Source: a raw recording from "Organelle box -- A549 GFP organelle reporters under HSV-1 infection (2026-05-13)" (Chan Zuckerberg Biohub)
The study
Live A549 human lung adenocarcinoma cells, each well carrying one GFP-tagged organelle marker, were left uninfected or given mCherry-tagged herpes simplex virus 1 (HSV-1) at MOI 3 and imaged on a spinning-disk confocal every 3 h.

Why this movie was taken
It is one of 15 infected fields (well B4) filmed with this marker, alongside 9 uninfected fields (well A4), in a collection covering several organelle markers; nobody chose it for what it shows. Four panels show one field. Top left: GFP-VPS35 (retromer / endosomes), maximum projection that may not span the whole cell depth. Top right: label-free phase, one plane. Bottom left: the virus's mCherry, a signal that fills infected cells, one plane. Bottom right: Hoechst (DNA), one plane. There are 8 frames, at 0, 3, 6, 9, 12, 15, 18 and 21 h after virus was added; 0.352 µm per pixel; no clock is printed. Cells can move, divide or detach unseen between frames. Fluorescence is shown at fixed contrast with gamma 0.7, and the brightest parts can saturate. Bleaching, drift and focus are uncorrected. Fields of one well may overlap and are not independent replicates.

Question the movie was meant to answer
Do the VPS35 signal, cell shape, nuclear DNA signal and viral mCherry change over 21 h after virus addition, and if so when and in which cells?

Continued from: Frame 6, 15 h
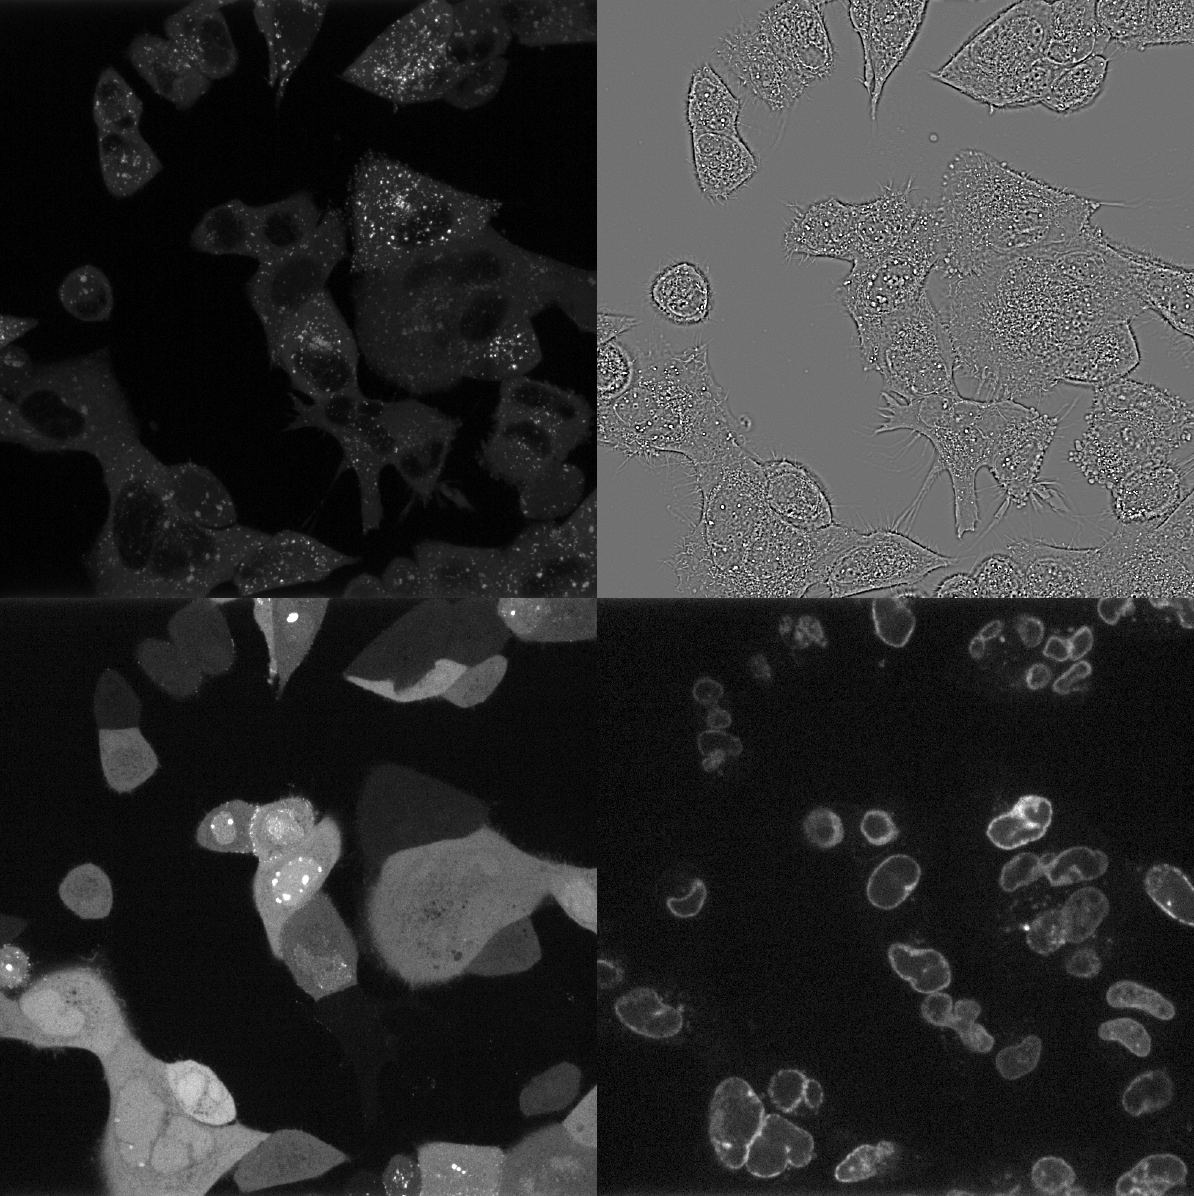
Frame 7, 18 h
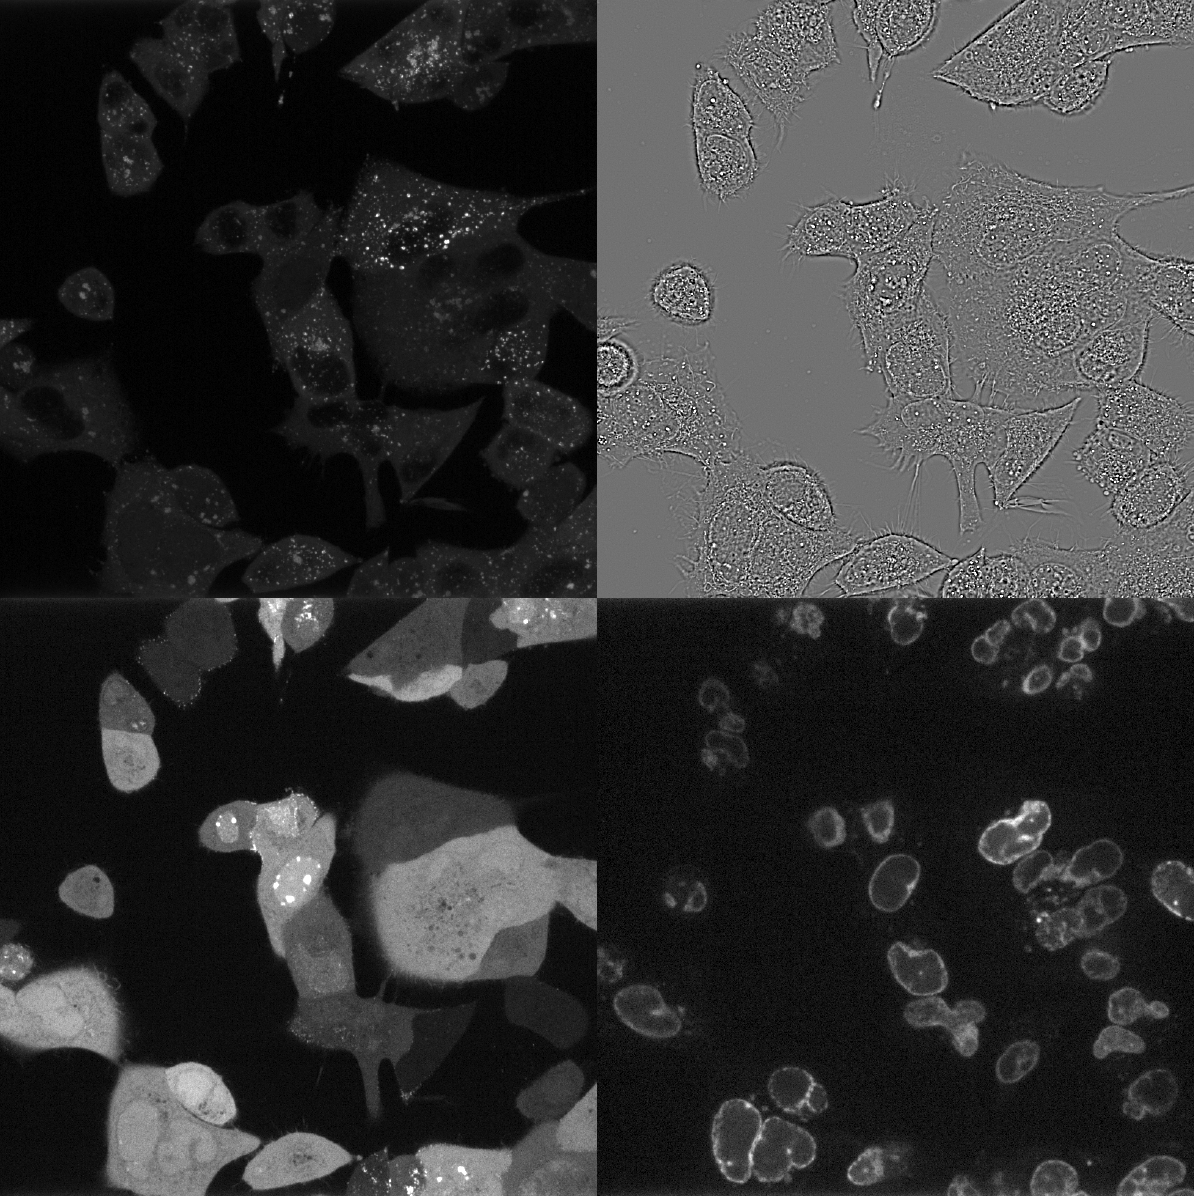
Late infection is deepening, and the lagging cells are catching up. The cell with retracted arms is now clearly mCherry-positive and has partly re-spread, its neighbour is faintly positive, and the upper cell of the upper-left pair has brightened and gained mCherry foci.

The large merged territory carries more mCherry and more reporter-excluding vacuoles among its clustered nuclei. Coarse VPS35 clumps lie in the same zone without clearly outlining the vacuoles, so swollen endosomes are one possibility among several. Across the field VPS35 puncta are fewer and coarser than at the start.

The mCherry dots on the margins of the faint two-lobed cells, few at 15 h, have become more numerous. Exported virions or particles bound from neighbours are both possible.

The evenly filled lower-left island has partly pulled apart. The first bright cell has separated, so its matched mCherry may have reflected parallel expression or a bridge that broke, but the other two nuclei still lie pressed together inside one outline without a visible border between cells, supporting their fusion. Around these nuclei the VPS35 haze no longer shows nuclear shadows, through leakage into the nucleus or cytoplasm thickening over it. Sharp steps around the large territory persist.

The granular cell's VPS35 cluster remains beside its nucleus, so that gathering is sustained. The strongly punctate cell's puncta have spread more widely as mCherry rises, so retromer endosomes remain recognisable well into reporter expression.

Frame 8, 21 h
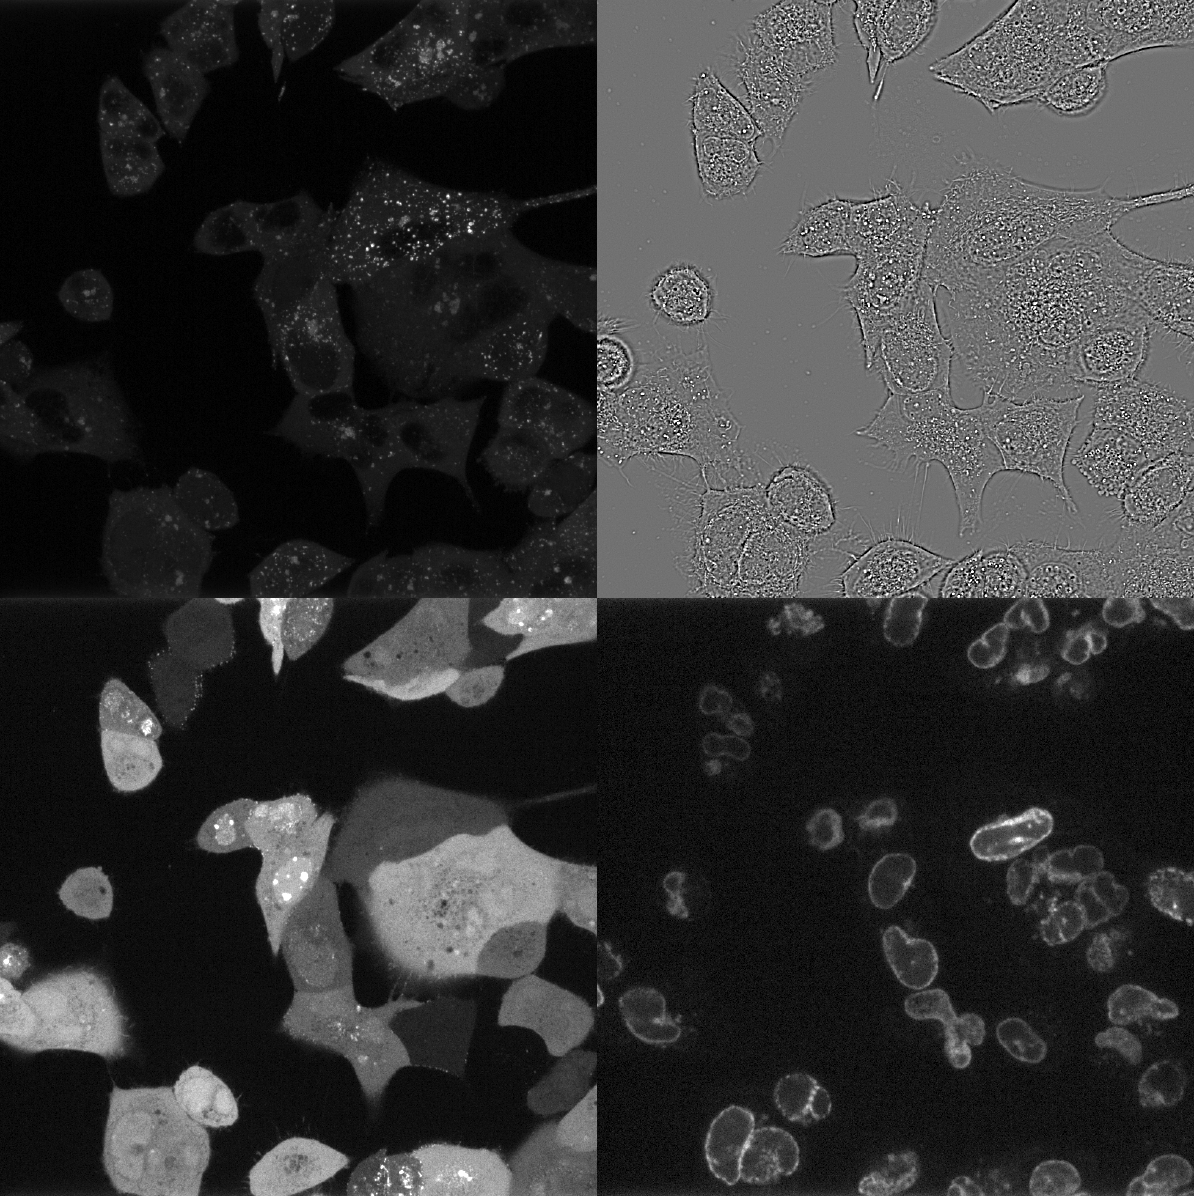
Late infection continues without widespread cell loss, and a few laggards account for most of the change. mCherry rises sharply in the previously faint cell below the large vacuolated one, while the re-spread cell brightens and gains clustered granules around its lobed nuclei. Foci also enlarge in the upper cell of the upper-left pair. The gap cells' nuclear foci have not grown in extent; their cores are too bright for the display to show further accumulation.

The studded two-lobed cells and the cell beside the re-spread one stay faint, so entry, viral expression or host restriction probably still differs between cells. If the two-lobed pair came from division, that may contribute: in other HSV-1-infected cells, dividing after viral expression began went with slower expression [PMC5676043].

In the lower-left island, the cell with two abutting nuclei has drawn in beside its bright neighbour, which was already compact, consistent with late adhesion loss, but most cells remain attached with marginated chromatin.

The strongly punctate cell keeps abundant, dispersed VPS35 puncta, and the granular cell keeps its cluster beside the nucleus. Elsewhere VPS35 is in fewer, coarser puncta: across the field their density has fallen by about 40% from the start, whereas uninfected fields barely change. Infection here is accompanied by sparser and coarser retromer endosomes on average, with wide differences between cells, rather than uniform loss.

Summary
Retromer, marked by GFP-VPS35, cycles between cytosol and endosomes, where it is known to recycle membrane proteins. HSV-1 is known to replicate in the nucleus and later use cellular membranes for envelopment. At 0 h the A549 cells were mostly spread, punctate for VPS35 and mCherry-negative. Several island-edge cells retracted by 3 h, and contraction opened wide gaps by 6 h. Viral mCherry first appeared at 6 h in a few cells, mostly with Hoechst pushed to a nuclear rim, as expected if viral replication compartments displace host chromatin. Expression then rose unevenly: nuclear foci present at 9 h in the gap cells were large by 12 h, the large strongly punctate cell became faintly positive at 15 h, and other laggards brightened at 18–21 h. These staggered schedules probably reflect differences in infection timing or host state. By 12 h two sets of neighbours had probably fused. Several rounded cells re-spread, and most cells remained attached at 21 h. VPS35 puncta persisted in many positive cells but became sparser and coarser overall.

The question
Largely answered for this field. Viral mCherry is absent at 0–3 h and fills about 10% of the cell area at 6 h, a third at 9 h, two thirds at 12 h, 86% at 15 h and nearly all by 18–21 h. Nuclear DNA marginates, first in the gap and island cells at 6 h and in most nuclei by 15–21 h. Cell shape changes from 3 h: cell cover falls from about 69% to 48% of the field by 9 h and then holds, while two uninfected fields spread and fill their gaps. Contraction also affects mCherry-negative cells, so it accompanies the infected well but is not tied to visible reporter. VPS35 puncta density falls about 40% and the remaining puncta coarsen; three other views support this, one infected field for both measures and two uninfected fields that stay nearly flat. Both bright and faint cells coarsen, so reporter level does not predict it, and contraction may contribute. VPS35 also dims by 44%, against 22–30% in the uninfected fields, so part of that loss is not infection, bleaching being one candidate.

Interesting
Chromatin margination can precede detectable mCherry, as in an upper-island nucleus at 6 h. Nuclear remodelling may begin before reporter accumulates. Moderately sure, because detection limits and focus matter. Test with ICP4 or ICP8 staining and frequent z-stacks.

Early rounding is partly reversible: the two small gap cells, compact at 3–6 h, had flattened and rejoined by 9 h while mCherry rose. This could be transient actin or adhesion remodelling rather than cytopathic death. Fairly sure of the reversal, unsure of the cause. Test with UV-inactivated virus, plus actin and focal-adhesion markers.

Local fusion is likely: the large dim cell and its neighbour differed in mCherry and VPS35 haze at 9 h and matched in both at 12 h, then stayed even around clustered nuclei, and two lower-left cells came to share one outline with two abutting nuclei. Fairly sure for these, though overlap is not excluded; many other contacts kept sharp steps. Test with two-colour mixed cells and membrane labels.

